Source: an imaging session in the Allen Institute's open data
# A motor cortex neuron that became easier to start and harder to stop

A mouse was given water for activating one neuron in its motor cortex. A burst lasting a second or two was enough. After each trial the neuron had to fall quiet before the next trial could begin.

By the second half of the session the neuron met the first demand better and the second worse. It had been active for 4% of a rest period. In the last ten minutes of the task it was active 73% of the time, while 22 other cells in the same field stayed, on average, where they had started. Most of its output came in spells of 12 to 40 seconds between trials, when it could earn nothing and only postponed the next drink. Late in the session the mouse spent 39% of its time waiting for its own neuron to stop.

This is one neuron in one mouse on one day. It suggests that reinforcement can be precise about which cell it affects and loose about when that cell fires.

## The circuit and the task

Layer 2/3 of primary motor cortex is a network of excitatory pyramidal cells and inhibitory interneurons. It combines input from sensory cortex, frontal cortex and thalamus, and drives the deeper cells that project to the brainstem and spinal cord. In ordinary skill learning nobody knows exactly which of these cells is responsible for a success. A brain–computer interface removes that uncertainty by making reward depend on one chosen cell, the conditioned neuron.

Daie and colleagues (2026, bioRxiv preprint) used this task in ten mice. They found that the conditioned neuron increased its activity within minutes while most surrounding cells changed little. They also found changes in local connectivity, concentrated in cells that are active before a trial begins.

Here an adult male mouse sat head-fixed in a tube. Its excitatory neurons expressed the calcium indicator GCaMP6s, and 23 hand-picked cells were followed about 125 µm below the surface, in upper layer 2/3. Activity is given as ΔF/F, the fractional rise in brightness, so a signal of 1 means that a cell has doubled its resting brightness. "Active" means a signal above 1. A "burst" is a sharp rise in this signal; individual spikes were not resolved.

At the start of each trial a water spout withdrew and a tone sounded. Whenever the conditioned neuron exceeded a threshold, the spout stepped closer, with a delay of about half a second. If it travelled 6 mm within ten seconds, a lick released water. A pause followed, and the next trial was held back until the neuron was below threshold.

The task ran for 21 minutes and 62 complete trials. After trial 36, at 10.8 minutes, the threshold was raised from a signal of about 0.4 to about 1.4. "Early" and "late" below mean before and after that change. The same cells had been recorded for four minutes at rest. Between rest and task the mouse did 45 other trials, with only four rewards and no traces available, and the neuron was already firing strongly when the recording resumed.

## One cell changed far more than the others

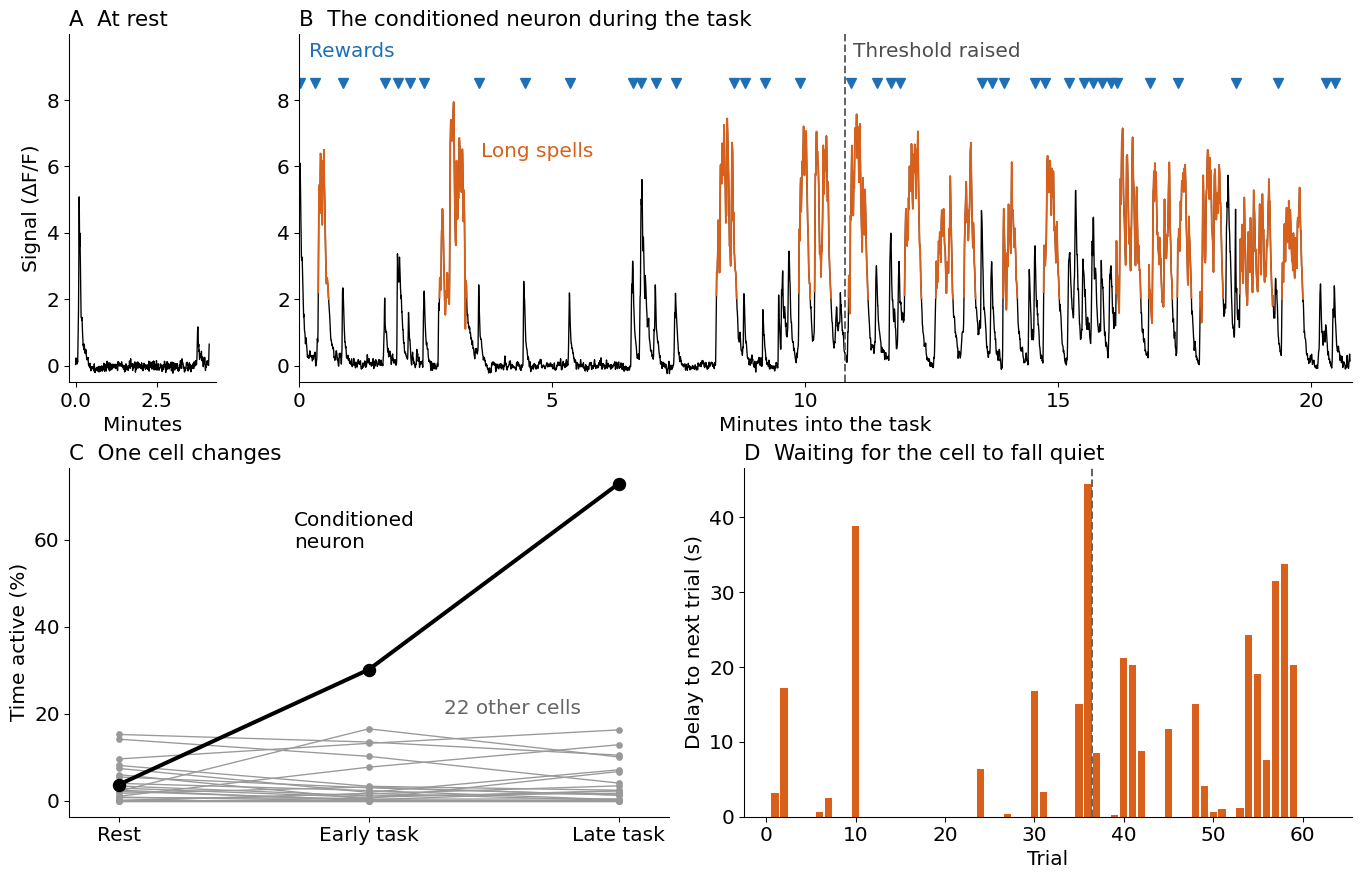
At rest the conditioned neuron was unremarkable. It became active twice in four minutes (panel A) and ranked eighth of the 23 cells. Its active time then rose from 4% at rest to 30% early in the task and 73% late (panels B and C). The other 22 cells averaged 4.0%, 3.7% and 3.8%. A few of them rose or fell severalfold, but none was active more than about a sixth of the time. From early to late, the conditioned neuron's mean signal grew by 1.43. No other cell gained more than 0.17.

The neuron changed in both how readily and how strongly it fired. Starting from quiet during an open trial, it began bursts at a rate of 4 per minute early and 12 per minute late (p = 0.001). The median peak of a rewarded burst grew from 2.4 to 3.5, although a higher threshold also favours larger bursts. Success rose from 18 of 36 trials to 21 of 26, despite the harder criterion.

Failure usually meant no burst at all. In 17 of the 23 missed trials the signal never reached 0.5. When a rewarded burst did come, it brought the spout within reach in a median of 1.5 seconds, and the first lick followed about a tenth of a second later.

The rise was not steady. The mouse succeeded on 7 of the first 10 trials, only 7 of the next 20, and then 25 of the last 32. The neuron was active for 21% of the first eight minutes and 70% of the remainder, so its increase began two to three minutes before the threshold was raised.

The likeliest explanation is that reward strengthened an input, or a pattern of behaviour, that drives this cell and few others. A general rise in cortical excitation would have lifted the other cells too. There was no comparison period with unearned rewards, so attributing the change to reinforcement rests partly on the published work.

## Most of the activity came when it could earn nothing

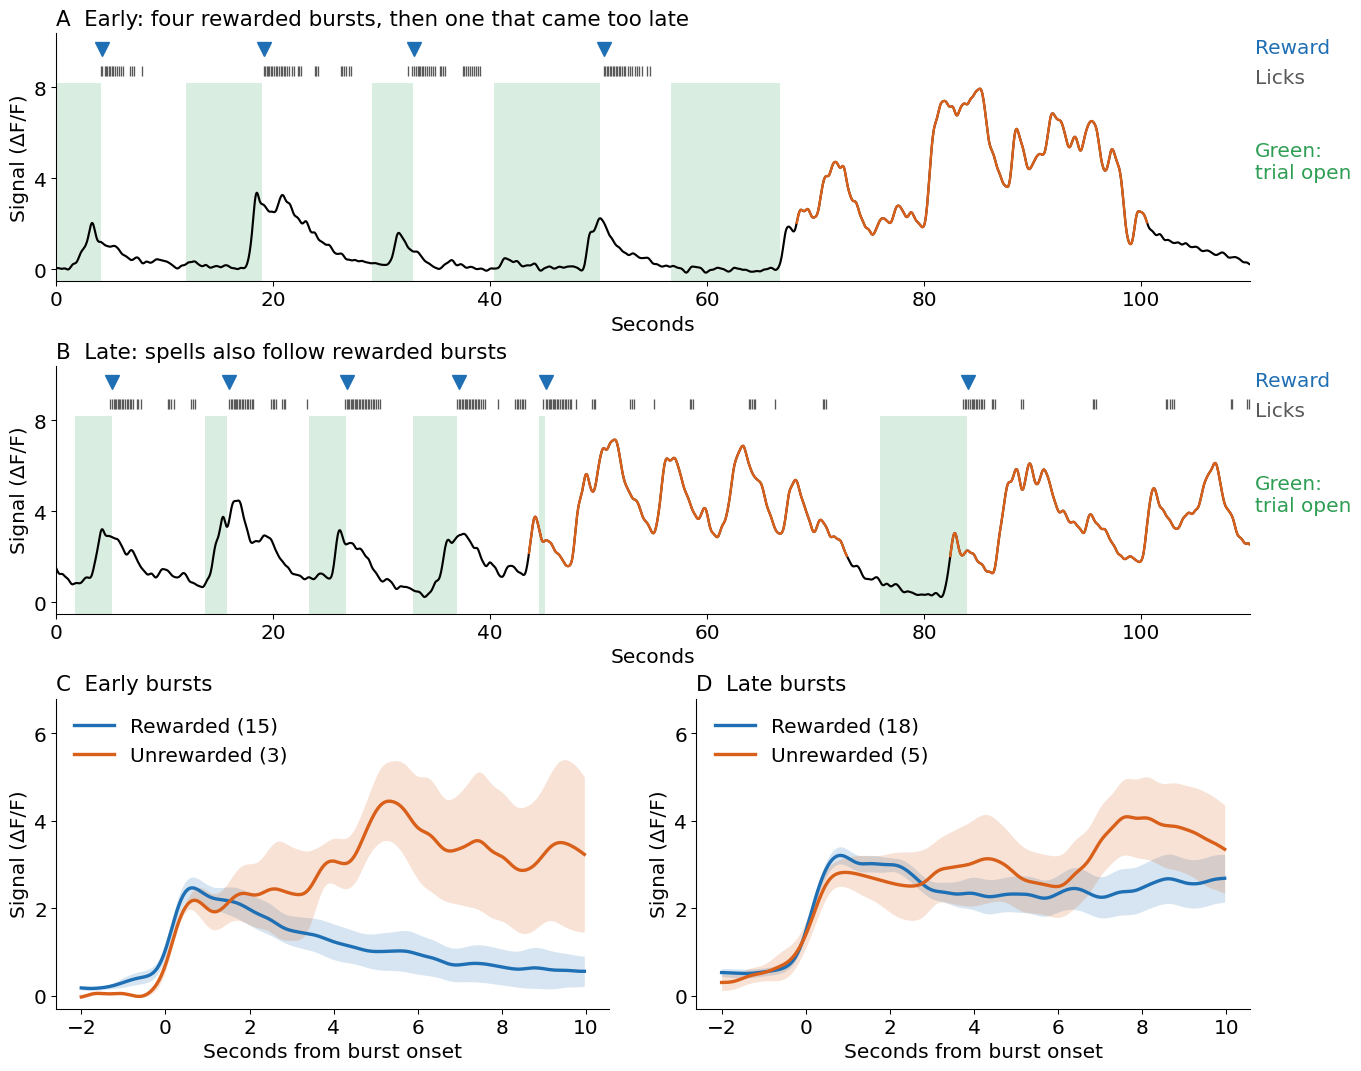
The conditioned neuron produced both brief events and long spells (panels A and B, with spells in orange). Counting stretches with a signal above 2, and ignoring dips shorter than two seconds, there were 35 lasting about 7 seconds or less and 17 lasting 12 to 40 seconds. Intermediate lengths were rare at nearby signal levels too. The long spells had a median duration of 20 seconds. Five occurred early, the first within half a minute of the start, and twelve late. They became more frequent but hardly longer.

Spells filled 31% of the session and held 72% of the neuron's summed signal. They reached a median peak of 6.5, about twice the 3.1 of a rewarded burst. By the same rule, no stretch in any other cell lasted more than 13 seconds.

Only 3% of spell time overlapped an open trial. The rules largely guarantee this, since a trial waits for the cell to be quiet and ends soon after it fires. But nothing in the rules makes a cell go on firing for half a minute once the trial is over.

Slow calcium decay explains only part of the duration. This neuron's signal took a median of 2.7 seconds to fall by half, against 1.0 to 1.7 seconds in the other frequently active cells, which lengthens each spell and inflates its active time relative to theirs. Within a spell, however, the signal rose again and again. A typical spell held five bursts, three to four seconds apart.

A spell therefore looks like the rewarded event repeated many times, each burst riding on the tail of the last. Intervals of several seconds suggest a recurring input from the network more than a single prolonged depolarisation of the cell. Calcium imaging alone cannot settle this.

## The excess cost the mouse water

Across the session, waiting for the neuron to fall quiet took 6.3 minutes, and the longest single wait was 44 seconds (first figure, panel D). Waiting consumed 23% of the early period and 39% of the late period. It grew even though the raised threshold made "quiet" easier to achieve.

Much of the improvement within trials was thus lost between them. With the waits left out, rewards would have risen from 2.2 to 3.5 per minute. They actually rose from 1.7 to 2.1. Successful trials did not become reliably faster either: the spout arrived a median of 4.4 seconds after the tone early and 4.0 seconds late.

Daie and colleagues noted the same side effect in milder form, with intervals between trials lengthening by 1.15 seconds on average. Here the mean wait grew by 4.7 seconds, although the two measures are not identical.

The feedback is lopsided, which may explain why the habit survived. A burst during a trial moves the spout and brings water within two seconds. A burst between trials has no immediate signalled consequence, and its cost is merely that a later tone comes later still. A learning rule that credits recent activity when reward arrives would detect the benefit easily and the cost hardly at all.

## Rewarded bursts were brief at first but later often ran on

The deadline sorted bursts by their outcome. On 33 trials the neuron's first burst earned water. On eight others it came after the deadline, or failed to bring the spout all the way in time.

The two kinds of burst began alike, with median signals of 2.2 and 2.0 in the first second. Five to ten seconds later, the signal had fallen to 0.65 after rewarded bursts but stood at 3.4 after unrewarded ones (p = 0.04, shuffling outcomes within the early and late periods).

The contrast was clearest in the early period (second figure, panels C and D; lines are means and shading is standard error). Only 1 of 15 early rewarded bursts ran into a long spell within ten seconds. Late in the session 8 of 18 did (p = 0.02). The gap between rewarded and unrewarded bursts also narrowed, but by no more than chance allows (p = 0.24). In the late examples the signal often sagged while the mouse drank and climbed again as licking ended, although tissue movement during licking may contribute to the sag.

One reading is that the mouse repeats whatever activates the neuron until something interrupts it. At first the arrival of the spout and the switch to drinking may have been enough, whereas later the activity resumed afterwards. This resembles the familiar tendency of animals to repeat an action when an expected reward fails to come.

That reading is a guess based on few events. There were only three early unrewarded bursts, and the outcome was not randomly assigned. One very early spell also followed a reward that had been obtained with no burst at all.

## Bursts were loosely tied to the tone, and slower to come after long waits

The tone had little detectable hold on the conditioned neuron. From a quiet state, bursts began at 8 per minute in the first three seconds after the tone and 5 per minute over the rest of the trial, a difference within chance (p = 0.18). They continued at about 4 per minute after a missed deadline. A modest response to the tone could be hidden in so few events, but there was no dependable tone-locked burst.

Late in the session, timing was related to what the neuron had just been doing. After a wait longer than five seconds, its first burst came a median of 6.2 seconds into the next trial. After shorter waits it came at 1.8 seconds (12 and 11 trials, p = 0.006). All five late misses followed long waits, while all 13 trials after short waits succeeded. A spell thus delayed the next trial and was then followed by a slower start.

Adaptation in the neuron, depression of its input synapses, or a mouse resting after effort could each produce this. Simple exhaustion fits poorly with the early period, when all five trials that followed long waits succeeded. The pattern was also noticed after the fact and needs confirming in other sessions.

## Other cells responded to what the burst achieved

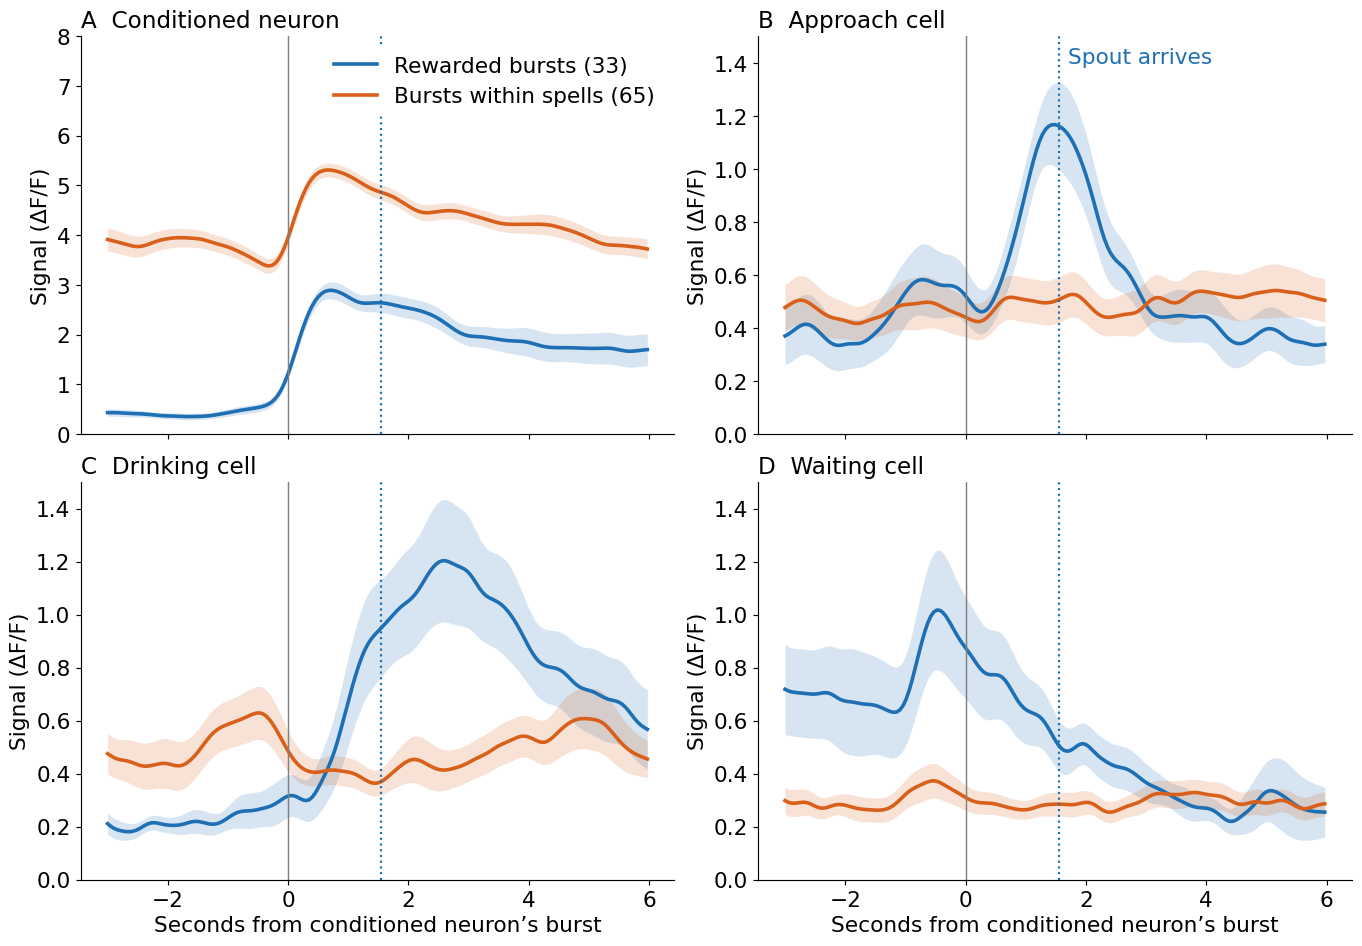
Four of the other 22 cells had sizeable responses around the spout's arrival or the reward, beyond what randomly shifted event times produced. Comparing rewarded bursts with bursts inside spells helps to show what drove them. The conditioned neuron fired in both cases (panel A), but only in the first did the spout approach and water follow.

An "approach cell" peaked 1.4 seconds after a rewarded burst began, about when the spout arrived (panel B). Its signal rose by 0.73 after rewarded bursts and by only 0.05 after bursts within spells. A second cell did the same more weakly, with rises of 0.27 and 0.08. Both also responded at the start of a trial, when the spout withdrew and the tone sounded. They probably receive sensory input about the moving spout, or take part in the mouse's reaction to it.

A "drinking cell" peaked later, at 2.6 seconds (panel C). It rose by 0.89 after rewarded bursts and not at all after bursts within spells. It also rose by 0.42 during licking that brought no water, so it is at least partly a mouth-movement cell. Its small bump before bursts within spells appeared only when the mouse had just licked.

This cell's response to reward shrank from 1.08 early to 0.44 late, while licking stayed at 17 licks in three seconds. The trend (rank correlation with time −0.38, p = 0.02) leans on the last few rewards, but growing satiety or a more predictable reward could account for it. The size of the response did not predict whether the conditioned neuron went on firing (correlation −0.02).

A "waiting cell" was most active while the spout was out of reach and the conditioned neuron was still quiet (panel D). Its signal averaged 0.71 at such times in open trials, against 0.31 during spells. It stayed just as high after a missed deadline and dropped after reward. Its average peaks just before the burst, but that lead was not statistically reliable.

Together these cells mark successive stages of a trial: waiting, approach and drinking. None joined the conditioned neuron's bursts within spells. Their correlations with it, and those of all the other cells, lay between −0.2 and 0.2. All 22 together predicted at most 7% of its fluctuations in held-out stretches of the recording. Whatever drives it lies largely outside this small sample.

## The spells occurred while the brain was still

Struggling or vigorous licking might activate a motor cortex cell, or shift the tissue enough to imitate activity. The spells showed little sign of either. Between measurements about a second apart, the brain moved a median of 0.13 µm during spells, 0.21 µm during quiet parts of trials and 0.76 µm during drinking. The session's one large jolt made the signal dip (second figure, panel A, near 99 seconds). Licks touched the spout 0.5 times per second during spells and 6.5 times per second during drinking, although licks could not be detected when the spout was out of reach.

The background glow, estimated from nearly silent cells, tended to dim slightly when the conditioned neuron was bright (correlation −0.17). That argues against contamination from surrounding fibres and against a field-wide surge of arousal. Background and brain motion together predicted less than a tenth of the neuron's fluctuations. Slow drift also ran the wrong way, since the other cells' resting brightness fell by 5 to 15% over the task.

The spells are therefore very probably real firing by one cell in a fairly still animal. A small repeated movement of a paw or the whiskers remains quite possible, because no video or pupil measurement was available.

One further uncertainty remains. The task program reserved a slot for blue-light stimulation after every trial, and the mouse had received an unidentified viral injection. The slot lasted about a fifth as long as the previous trial and its wait, so a long spell also lengthened the next pause. The fluorescence showed no step when the slot began, and the neuron showed no consistent response then. Six of the 17 spells began inside a slot, but slots held 16% of spell time, no more than their share of the session. Light is unlikely to have driven the spells directly, but the records do not say whether any was delivered.

## What this session adds

The selective increase in one conditioned neuron agrees with earlier work. What stands out here is how little of the increase was confined to the moments when it was useful. The neuron became three times as likely to start firing during a trial, its rewarded bursts more often ran on into long spells, and the cells that tracked the trial did not follow it into those spells.

A plausible guess is that starting and stopping are learned separately, each according to the feedback it receives. If so, giving the mouse an immediate signal whenever the neuron delays a trial should shorten the spells while leaving the rewarded bursts intact.

